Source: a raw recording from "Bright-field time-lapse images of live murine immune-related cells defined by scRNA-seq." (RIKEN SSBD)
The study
Single live mouse cells were filmed without a label, then isolated by an automated cell picker and profiled by single-cell RNA sequencing, which gave each cell its type. One set covers three cell lines (T cell, leukemia, hematopoietic progenitor), apparently imaged as a mixture (inferred from the file name); another covers primary blood mononuclear cells.

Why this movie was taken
It is one of many recordings in a collection pairing each cell's appearance over time with its sequencing-defined type; it was not chosen for an event. This cell was assigned to the hematopoietic progenitor line. Greyscale transmitted light, Nikon Ti2-E, 20x objective, one focal plane; brightness is optical contrast and depends on focus, not a reporter. 30 frames, 1 min apart, 0 to 29 min. The field is a 32 x 32 µm crop, enlarged 4x to 0.08 µm per pixel (original 0.32), with one fixed contrast and no frames dropped or averaged. The crop appears re-centred on the cell in each frame (inferred), so travel cannot be measured and neighbours or debris may shift with the crop. Any other cell is of unknown type. No treatment, stimulus or control is recorded; medium, temperature and substrate are unknown.

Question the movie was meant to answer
What do the outline, surface and internal texture of this cell look like over 29 min, and do they change?

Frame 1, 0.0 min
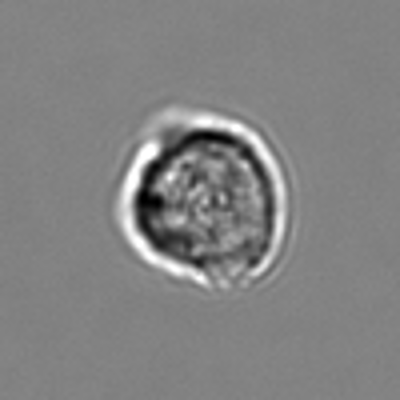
This is a single cell from a mouse hematopoietic progenitor line, the type assigned afterwards by its RNA profile. Such progenitors usually grow in suspension or weakly attached. In related blood cells, a thin actomyosin cortex under the plasma membrane pulls the cell toward a sphere, while local actin assembly pushes out ruffles and lamellipodia, and weak points in the cortex let pressure inflate blebs. A large nucleus typically fills much of the interior, with mitochondria, vesicles and granules in the remaining cytoplasm. With no stimulus recorded, the movie asks how much this surface and interior remodel on their own over 29 minutes.

The cell now looks intact and rounded, about 13 to 14 µm across, with a sharp refractile edge that suggests the membrane still separates dense cytoplasm from medium. Its cortex is not uniform: the smooth rim is interrupted at two sites on roughly opposite sides, one carrying a faint, low-contrast bulge and the other a small ruffled or folded patch. These are probably thin protrusions or shallow blebs, which one frame cannot distinguish. The interior is finely granular, with a dense spot against one edge that could be a vesicle or granule cluster; no nuclear boundary can be identified confidently.

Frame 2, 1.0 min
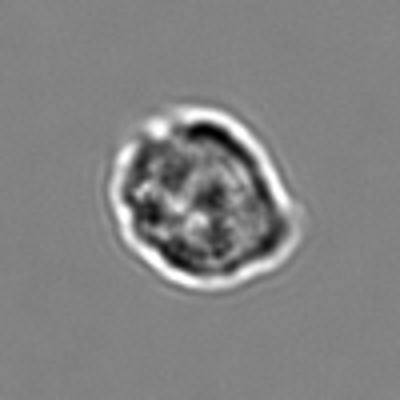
The cell is remodelling its surface within a single minute, so the cortex is active rather than holding a fixed round shape. The ruffled patch has gone and a smooth, continuous edge has taken its place, while a blunt corner with a faint fringe now pushes out from a neighbouring stretch of the margin, making the outline angular. At the other site, the low-contrast bulge has given way to a compact refractile bead set in a gap in the rim, perhaps a small bleb or a folded-back protrusion seen end-on.

Local actin assembly with myosin-driven retraction elsewhere would explain protrusions swapping sites this fast; pressure-driven blebbing could also contribute. A whole-cell turn in the plane is less likely, because the dense spot near the edge has barely moved, though a partial roll remains possible. The interior looks coarser and patchier, which could mean moved organelles but equally a small change in focus.

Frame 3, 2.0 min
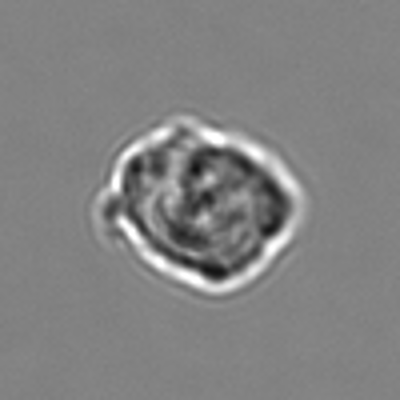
The cell keeps redistributing its protrusions. A new thin, low-contrast bulge about 2 µm deep emerges from a margin that was smooth a minute ago, beside a break in the refractile rim. Where the compact bead sat, the margin now comes to a low peak, so the bead was probably a brief fold or small bleb that was resorbed or spread out. The blunt corner on the opposite side persists but is broader and has lost its fringe. With corners now at several sites, the outline is closer to a diamond than a circle, suggesting that cortical pulling and pushing are spread around the cell, with no single dominant front.

A curved line now runs inside and roughly parallel to one edge, possibly part of the nuclear envelope, with organelles in the cytoplasm outside it. The dense spot used earlier to argue against a turn can no longer be followed confidently, so cell rolling, internal rearrangement and a focus shift all remain possible.

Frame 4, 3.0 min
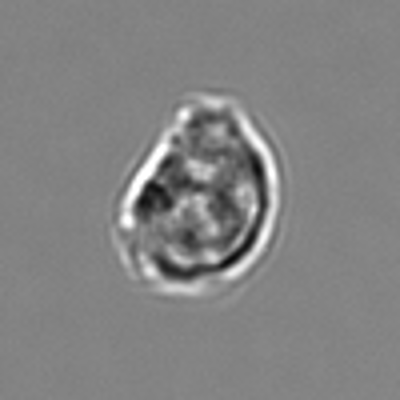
The cell has shifted from several competing corners to one axis: it is now pear-shaped, about 16 by 12 to 13 µm, with a blunt, roughly 4 µm-wide end opposite a broad, rounded body. The narrow end may have grown from the low peak seen a minute ago while the neighbouring corner was pulled in to a smooth curve. Actin-driven extension at one end with myosin contraction along the flanks would explain this, but a turn that swung the old corner into that position is a real alternative. Which end would lead is unknown, since travel cannot be measured.

The broad end has a gap in its refractile rim, spanned by a thin, low-contrast bulge, probably the earlier bulge widened or a new one beside it. The curved internal line now follows the opposite flank of that end, consistent with a large nucleus sitting there and a rotation or roll, though still unproven. A dense cluster near the other flank may be grouped organelles, or a focus effect.

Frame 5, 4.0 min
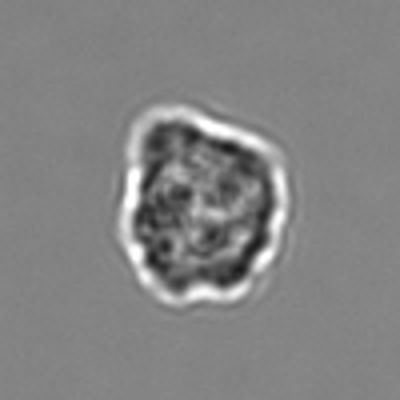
The pear-shaped polarity was short-lived: the cell has redistributed its cortical activity around the whole margin. The narrow end is now a broader, shorter lobe set to one side, beside a long, flattened to slightly concave flank. It may have been partly pulled back, or swung sideways by a turn. At the opposite end, a shallow notch separates two low bulges, and the flanks are gently scalloped. Alternating patches of stronger contraction and outward pressure or actin assembly would produce this outline. Nothing suggests a division furrow, because the notch is shallow and one-sided.

The gap in the refractile rim has closed, so the thin bulge there was probably resorbed or has moved out of focus. The dense cluster beside it has given way to smaller, scattered spots, perhaps dispersed organelles. The curved inner line is fainter and broken, leaving the nuclear boundary uncertain. A roll or focus shift could explain much of this interior change, but the new notch and lobes do show the outline has changed.

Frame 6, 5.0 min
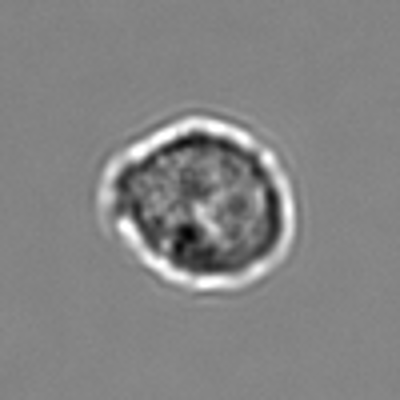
The cell has lost most of its local indentations and become a smoother body, so the notch at 4 min was a passing cortical deformation, which further weakens division as an explanation. The two low bulges have merged into one convex margin and the scalloped flanks have evened out, as expected if cortical tension became more uniform or a local contraction let go. Smoothing is not the same as rounding: the whole outline is still about 16 by 13.5 µm, no less elongated than a minute ago.

One side still bulges: a low-contrast lobe about 4 µm wide and 1 to 2 µm deep meets the bright rim at an abrupt step, with darker material reaching into its base. It is probably the earlier side lobe carried round and shortened, because the outline and the interior pattern both fit an in-plane turn of about 55°; a new bleb or thin lamella remains possible. The same turn would explain why the long axis now lies roughly across its former direction.

A very dense cluster, about 2 µm across, has appeared near one flank while the rest of the interior looks finer. Organelles may have gathered there, but a partial roll or focus shift could equally reveal them. The nuclear boundary remains unclear.

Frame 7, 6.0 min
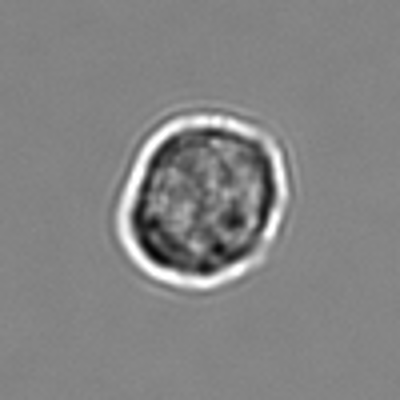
The cell has taken back its side lobe and smoothed its margin. The outline is now a slight oval about 15 by 13 µm, having been about 16 µm along the lobe's axis, and a continuous, smooth refractile rim runs where the step was. Resorption within a minute suits a bleb whose membrane regained a contractile cortex, or a thin lamella whose actin was disassembled; the frames cannot separate these. Almost opposite, a short gap in the rim now carries a faint bulge less than 1 µm deep, so small-scale surface activity continues. The long axis has swung by about 75°, so the cell may have turned again, but a turn carrying the old lobe to the new bulge would need well over a quarter revolution, and a new site is the simpler guess.

The dense cluster is replaced by several separate spots, mostly toward the same side of the cell, consistent with organelles dispersing or with a turn, roll or focus shift. A curved band now lies just inside one margin, perhaps cytoplasm squeezed between nucleus and cortex, but no complete nuclear outline is visible.

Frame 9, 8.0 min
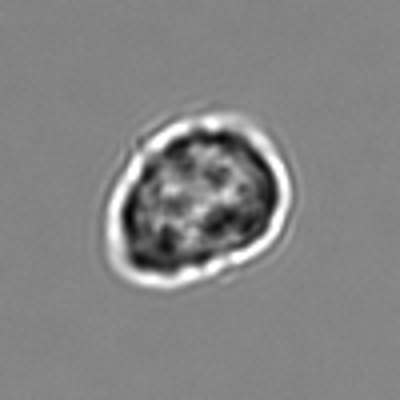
The cell has re-elongated, now about 16 by 12 to 13 µm, up from a slight 15 by 13 µm oval at 6 min, showing that the smoothing then was a pause and the cortex is still active. It did so in two steps. At 7 min one end pushed out a broad lobe with a weakened rim and granular material just inside it, next to a gap where the earlier faint bulge had been. By 8 min that end is a smooth, evenly rimmed curve, while the opposite end has become a blunt corner between a flattened, finely scalloped flank and a flank with a small nick.

Myosin contraction along the flanks, with cytoplasm pressed toward whichever end resists least, would probably explain this. In-plane rotation alone cannot, because the ratio of length to width rose over both minutes; a partial roll that tips an elongated cell into view could contribute.

The interior now has coarse, dense patches, including one about 3 µm long beside the flattened flank. Organelles may have clustered, or focus shifted. The curved band is no longer recognisable, so its link to the nucleus remains unsupported.

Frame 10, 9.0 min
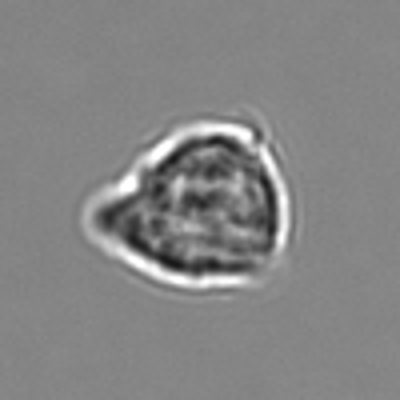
The cell has polarised again, more sharply than at 3 min: one end has drawn out into a tapered, roughly 3 µm-wide tip, giving a teardrop about 16 to 17 µm long and 13 µm across. The tip probably developed from the region of the earlier blunt corner. Dense material reaches into it, so it contains cytoplasm and is not just a thin membrane fold. One flank has become concave at its base, with a bright knot there that may be a fold, suggesting local cortical contraction helped squeeze the tip outward. Actin-driven extension or a retracting, uropod-like tail could look the same, and without measurable travel front and rear cannot be assigned.

The opposite end has flattened between two corners. One carries a rim gap with a very faint fringe beyond it, and at the other the rim fades, perhaps over a small thin protrusion.

The coarse interior patches have given way to finer texture with streaks along one flank. Organelles may have been redistributed as the cell stretched, though a roll or focus shift remains possible.

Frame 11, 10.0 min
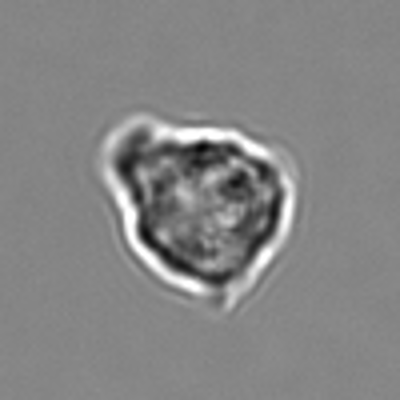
The cell has probably turned by roughly 25 to 50° while blunting its drawn-out tip. The tapered end, the rim gap and the faded corner seen at 9 min each have a likely counterpart displaced the same way around the margin, so a turn explains this interval better than three protrusions independently changing sites. It is not purely rigid, because the taper is now a broader lobe, about 3 to 4 µm wide, on a more compact body. Cortical contraction at its base may have eased, or the lobe may have been partly pulled back; dark material still within it suggests it retains cytoplasm.

The faded corner has become a small pointed protrusion at a break in the rim, and the former gap is now spanned by a thin bulge, so local membrane remodelling also continues.

A dense cluster, about 2 µm across, now stands out amid coarser granularity. Organelles may have gathered, though a roll or focus shift could also reveal them.

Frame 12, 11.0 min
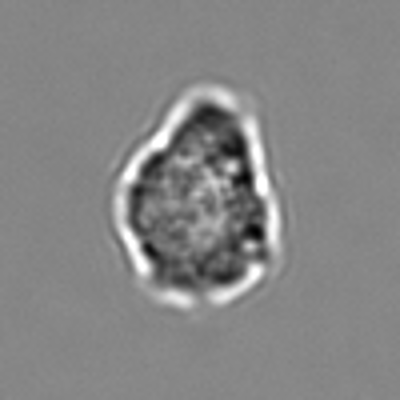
The cell has stretched again into a pear shape, about 18 by 13 µm, and the lobe is now part of the body. At 10 min it was a narrow knob with a distinct base. Now its flanks slope smoothly into the rest of the cell and granular cytoplasm fills it, as expected if contraction at its base eased and cytoplasm flowed in. The lobe, the pointed break and the thin bulge all have plausible counterparts displaced about 45 to 65° the same way, so a turn probably contributed here too; the broadened taper shows real deformation as well.

The pointed protrusion is no longer distinct. The broad end's rim is now split into segments by several gaps, one newly evident, perhaps thin membrane there or edges out of focus.

Compact dense and bright spots now line one flank, possibly vesicles or granules displaced to the cell's edge around a large nucleus. The finer central texture and weaker dark inner margin suggest focus also shifted, so their regrouping is uncertain.

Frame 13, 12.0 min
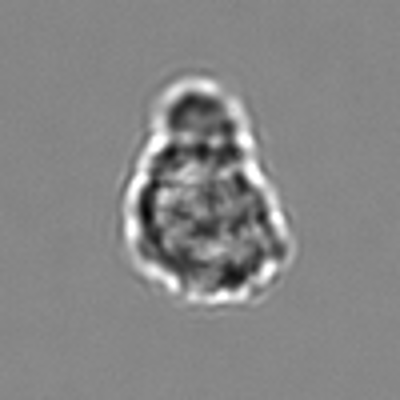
The cell has set its narrow end off from the body again, so the merging seen at 11 min was temporary. The tapered end is now a rounded cap, about 5 µm wide inside its rim, above a shallow waist with a bright knot on each flank. Overall length and width barely changed, and the taper kept its direction, so this looks like local reshaping more than a turn. A band of cortical contraction at the waist, with pressure or actin assembly rounding the cap, would probably explain it. The waist is too shallow and off-centre to suggest division.

Small bright and dark spots now line up across the waist, while the cap looks smoother. Organelles may be held back between the nucleus and the cap, though a membrane fold crossing there could look similar. In the body, a dark curved band partly encloses a rounded area about 8 to 9 µm across, which strengthens the case for a large nucleus there, still without a complete outline. The broad end's rim gaps have rearranged, leaving a thin-edged corner.

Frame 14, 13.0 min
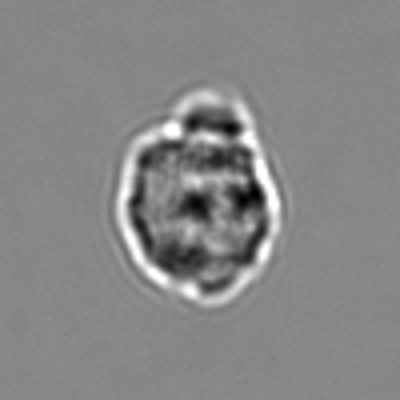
The cell has pulled part of its cap back and rounded its main body, so the narrow end is becoming a small lobe on a fuller cell. The cap now stands about 3.5 µm high, down from nearly 5 µm, while the body next to it has widened into a shoulder on one flank. Cytoplasm probably moved from the narrowing cap and waist into the body as cortical tension there rose. The constriction is lopsided: one flank meets the cap at a sharp notch with a bright knot, while the other runs almost straight.

A nearly continuous bright arc now crosses the cap's base where separate spots lay, which favours a fold or overlapping edge over lined-up organelles. A bleb with cortex remaining at its base could look similar.

At the opposite end, the rim gaps and thin corner have given way to a continuous edge with a shallow bulge. Two dense clusters now stand out inside, by regrouping or a focus shift, and the proposed nuclear outline is less clear.

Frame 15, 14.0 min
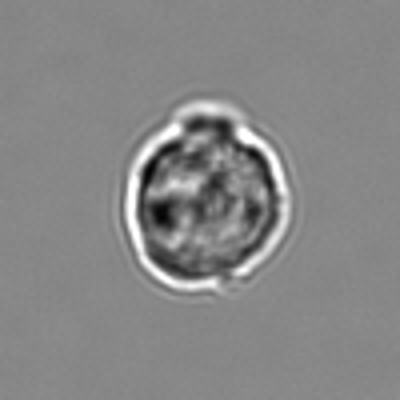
The cell is taking its lobe back into a rounder body. The cap now stands only about 2 µm high, down from about 3.5 µm, and overall length has dropped from about 17 to 15 µm while width stays near 13 µm. The volume drawn in has therefore probably gone into the cell's thickness, unless the lobe tipped partly out of the plane. Contraction of the cap's own cortex would explain the retraction.

The bright arc across the cap's base has gone, and mottled material now runs from body to cap through an opening flanked by thick rim on both sides. This fits a fold flattening out, or old cortex at a bleb's base breaking down as the bleb is resorbed. The lopsided notch and straight flank have become nearly symmetrical shoulders.

At the opposite end, the shallow bulge has been replaced by a small rim break with a faint fringe, perhaps a tiny new protrusion. The dense clusters now lie nearer the flanks, by internal movement, a roll or a focus shift.

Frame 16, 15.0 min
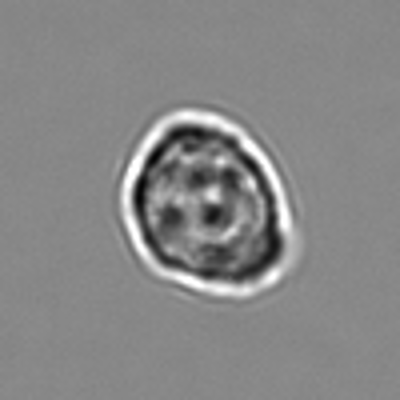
The cell has finished absorbing its cap and is already bulging elsewhere, so the rounding begun at 13 min did not end in a resting sphere. A smooth, evenly refractile rim now runs where the cap and its two shoulders were. Toward the opposite side, a broad, blunt corner has formed near the small rim break seen a minute ago; its rim is faint and dark material fills its base. The cell is now a lopsided oval, about 16 by 13 µm. Cortical contraction at the old lobe probably pressed cytoplasm toward a less resistant stretch of the margin, though local actin assembly could also push the corner out. The faint rim does not by itself show weak cortex, because this cell's refractile edge is generally dimmer wherever it bends sharply outward. A large in-plane turn is unlikely if the dense cluster near one flank is the same one, since it has shifted only slightly.

Several separate, rounded dense spots, roughly 1 to 2 µm across, now stand out, including one near the centre. These could be nucleoli or chromatin clumps in a large nucleus, or organelles above or below it. The thicker dark inner margin suggests a focus change helped reveal them.

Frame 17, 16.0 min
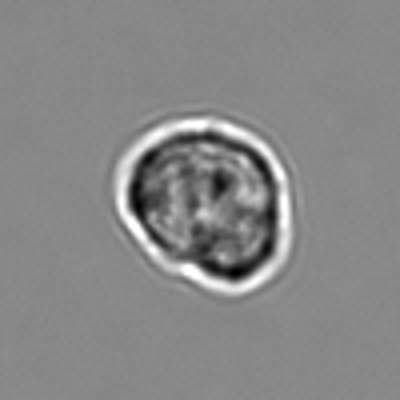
The cell has smoothed its margin without truly rounding: it is still an oval about 15.5 by 13 µm, barely shorter than a minute ago, while its blunt corner has become a broad lobe with a better-defined edge. A continuous refractile rim now circles the whole cell, including the corner's formerly faint stretch. The corner has become less sharply bent, which alone would brighten its optical edge, so new cortex under a bulging membrane or a thin lamella drawn in are possible causes but are not reported here. The opposite end has flattened into a wide curve, so cortical tension probably pulled that end inward.

On one flank, a slight inflection has deepened into a shallow notch with a bright knot, marking one side of the lobe's base. Local contraction or a membrane fold could make it. It has no partner on the other flank, so it does not suggest division.

The separate rounded spots have mostly given way to streaks and one wedge-shaped dense patch. Nucleoli would not normally dissolve this fast without a change of cell state, so a roll or focus shift, or moving organelles, is likelier. The spots remain unidentified.

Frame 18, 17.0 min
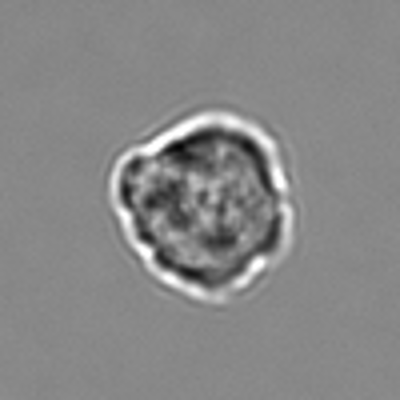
The cell has broken its even rim into several small lobes and indentations, so the smooth margin at 16 min was brief, even though the body as a whole has widened to about 15.5 by 14 to 15 µm and is less elongated. A lobe about 3 to 4 µm wide now stands out beside a sharp notch with a bright edge, on a margin that was smoothly convex a minute ago. It could be a new outpocketing beside a local contraction, or the old lobe and its notch carried about a quarter-turn or more around. They keep the same order around the margin, but the lobe is narrower, so rotation alone is not enough.

On the far flank, a low, thin-rimmed bulge lies between two breaks in the refractile edge, and the end next to it is faint. Membrane may be bulging where cortex is weak, or thin actin-filled folds may be forming.

The wedge-shaped dense patch and streaks have given way to fine mottling with a few diffuse dense patches. The thinner rim suggests a focus change or slight flattening, so organelle movement cannot be separated from it, and no nuclear outline is resolved.

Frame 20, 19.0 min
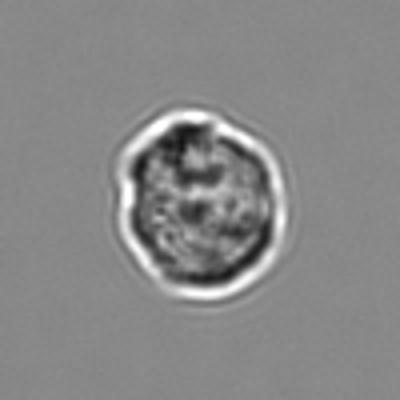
The cell has drawn in its scattered lobes and regained an almost continuous refractile rim, then started to bulge at one end. By 18 min the 3 to 4 µm lobe had shrunk to a low, thin-edged bulge across a rim gap, and the far-flank bulges had mostly smoothed out. Returning cortical contraction would probably explain this, as in bleb resorption, though thin actin-filled folds could also be withdrawn. By 19 min that gap has closed beside a shallow dent, while the neighbouring end forms a blunt lobe, taking the cell from nearly round to about 15 by 13.5 µm. The lobe could be a new outlet for cytoplasm or the old site carried round by a turn.

Dense material now fills the lobe's base, with a bar about 3 µm long and a rounded spot deeper inside. Organelles may have moved there, but a roll or focus shift could reveal them. A pale band inside one margin appears at both 18 and 19 min, possibly cytoplasm beside the nucleus, still without a complete nuclear outline.

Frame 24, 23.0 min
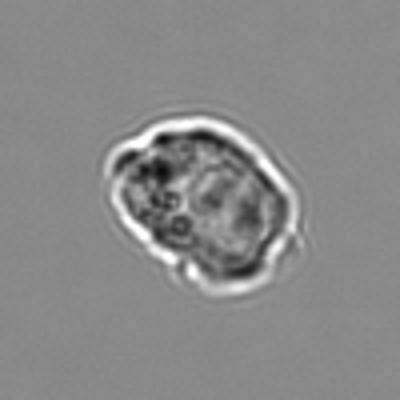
The cell has stretched, rounded and stretched again, while keeping its dense organelles at one pole. At 20 and 21 min it was about 16 by 12 to 13 µm, with dense clusters in the broad end. By 22 min it had shortened to about 14 by 13 µm, with one flank concave and a rim gap near the clusters. It is now about 16 by 12 µm again. Clusters and long axis have both swung roughly 50° the same way since 21 min, so an in-plane turn probably accompanied the cortical contraction.

This persistence makes real organelle grouping likelier than earlier notes allowed. Ring-like bodies 1 to 2 µm across beside the clusters are probably vesicles or granules, their rings partly optical. The rest of the cell holds a smoother area, partly bounded by a curved line and containing two diffuse dense patches: the best candidate yet for nucleus and nucleoli.

A sharp notch with a bright knot now cuts one flank, and a thin fringe borders a dent at the organelle-poor end, perhaps a membrane fold or thin lamella.

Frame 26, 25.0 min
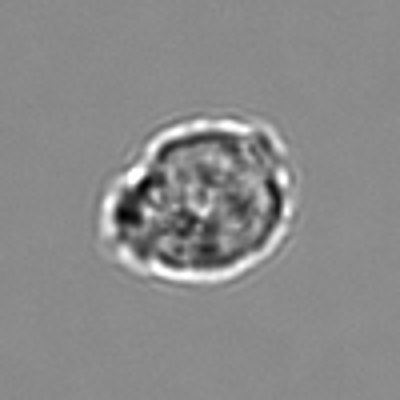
The cell has swapped one constriction for another while keeping its dense organelles at the same pole. By 24 min the sharp flank notch had relaxed to a shallow concavity and the organelle-rich end was broad and smooth, so the notch was a passing contraction or fold. By 25 min that end carries a blunt lobe, about 6 µm wide and 2 to 3 µm deep, bounded by a bright knot on one flank and a rim break on the other. Dense material fills it, so cytoplasm and organelles entered it; cortical contraction at its base probably pressed them outward.

At the organelle-poor end, the fringe gave way to a small point and then a low bulge between rim breaks with streaks beneath, perhaps folded membrane. Both ends and the long axis have swung about 60° the same way since 23 min, continuing the earlier direction, so a sustained in-plane turn of roughly 30° per minute probably accompanied the reshaping.

Coarse mottling has replaced the ring-like bodies and the smooth area proposed as nucleus. A roll or focus shift could hide them, but that identification is now weaker.

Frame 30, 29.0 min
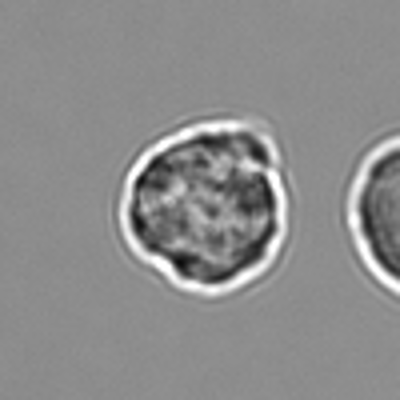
The cell made one of its strongest deformations of the movie, then largely hid or undid it within a minute. At 26 min a sharply set-off outpocketing, about 6 µm wide and 4 µm deep, stood at the organelle-rich end, probably the 25 min lobe enlarged. A ring-like body inside supports real entry of vesicles or granules. A fainter lobe stood out on the far shoulder, and a straight bright line across the body was probably a membrane fold. By 27 min the cell was nearly round, about 13 µm across, and its projected area had dropped by about a fifth, from 160 to 130 µm², the smallest of the movie. Cytoplasm drawn back into the body would have to thicken it; otherwise the cell rolled so that lobes lay above or below the body. The thinner rim shows that focus changed too, so cortical retraction is likely but not proven.

By 28 min the area had mostly returned. From 28 to 29 min a small lobe persists at one shoulder, close to where the fainter lobe stood, which favours partial hiding at 27 min. A bright knot marks its base at 29 min, while the opposite flank dents inward. The dense material is now in patches around the margin, so the organelle-rich pole no longer holds. At 29 min a neighbour of unknown type enters view about 5 µm away; the lobe predates its appearance, so no response can be inferred.

Over 29 minutes, then, the cell stays intact and does not divide, its surface remodelling repeatedly without settling on one axis.

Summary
This single progenitor-line cell keeps a continuous body about 13 µm wide while its surface repeatedly bulges, pinches and smooths. In related blood cells, a contractile actomyosin cortex raises pressure and rounds the cell, while weak cortex or local actin assembly lets lobes emerge. That balance probably operates here, though neither actin nor myosin was imaged. Small bulges interrupted the rim at 0 min. The cell was pear-shaped at 3 min, smoothed to a slight oval by 6 min, then drew out a tapered end from 8 to 12 min, reaching about 18 µm long. A waist set off a cap at 12 min, which was absorbed by 15 min. The cell was nearly round at 18 min. New lobes and stretching followed, up to a strong outpocketing at 26 min. By 27 min the cell looked round and its projected area had fallen by about a fifth, so it had thickened, rolled or changed focus. A small lobe and an opposite dent remained at 29 min. Dense material, probably organelles, appeared grouped at one end from about 20 to 26 min, then patchy around the margin. In-plane turns probably occurred at 3 to 5, 9 to 11 and 21 to 25 min; out-of-plane rolls are likely but cannot be measured.

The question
The movie answers partly. The outline clearly changes: pear-shaped at 11 min, nearly round at 18 and 27 min, with a lobe and dent at 29 min. The surface also changes: rim gaps and faint bulges at 0 and 11 min contrast with a continuous rim at 16 min, and notches, bright knots and small lobes come and go. The optical rim dims wherever the edge bends sharply outward, so a faint rim alone does not show thin or missing cortex. Internal texture varies from fine granules (0 min) to a dense cluster (5 min), streaks (16 min) and coarse patches (29 min), but one focal plane cannot separate organelle movement from rolling or defocus. No complete nuclear outline is ever resolved. One cell cannot show what is typical: of two other recordings of this line, one cell alternated between elongated and round in much the same way, while another kept a rounder body.

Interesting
1. Lobes form and disappear within about 1 to 3 minutes, often with a bright knot at the base (12 to 15 and 25 to 27 min). In other cells, blebs expand in 10 to 30 seconds and retract over 1 to 2 minutes (PMC4632591), so one frame per minute would miss most of their growth, and the 12 to 15 min cap withdrew somewhat slowly for a bleb. Actin-driven protrusions remain possible. Remodelling is likely; mechanism is uncertain. Test: film membrane and actin markers every second or so, with myosin or Arp2/3 inhibition.

2. Elongation and rounding alternate over a few minutes without a fixed axis. Cultured human progenitors can polarise, with actin at the front and a uropod behind (PMC2794375), so this could be spontaneous, unstable polarity, but a persistently pear-shaped cell tumbling out of plane could mimic some of it. Confidence is moderate. Test: fast three-dimensional imaging of many cells, with uncropped tracks to relate shape to travel.

3. Dense material stays near one end from about 20 to 26 min while the long axis swings by about 100° between 21 and 25 min. It may mark a transient organelle-rich pole, perhaps near the centrosome. Confidence is low to moderate. Test: label nucleus, centrosome, mitochondria and lysosomes, and image through the full depth.

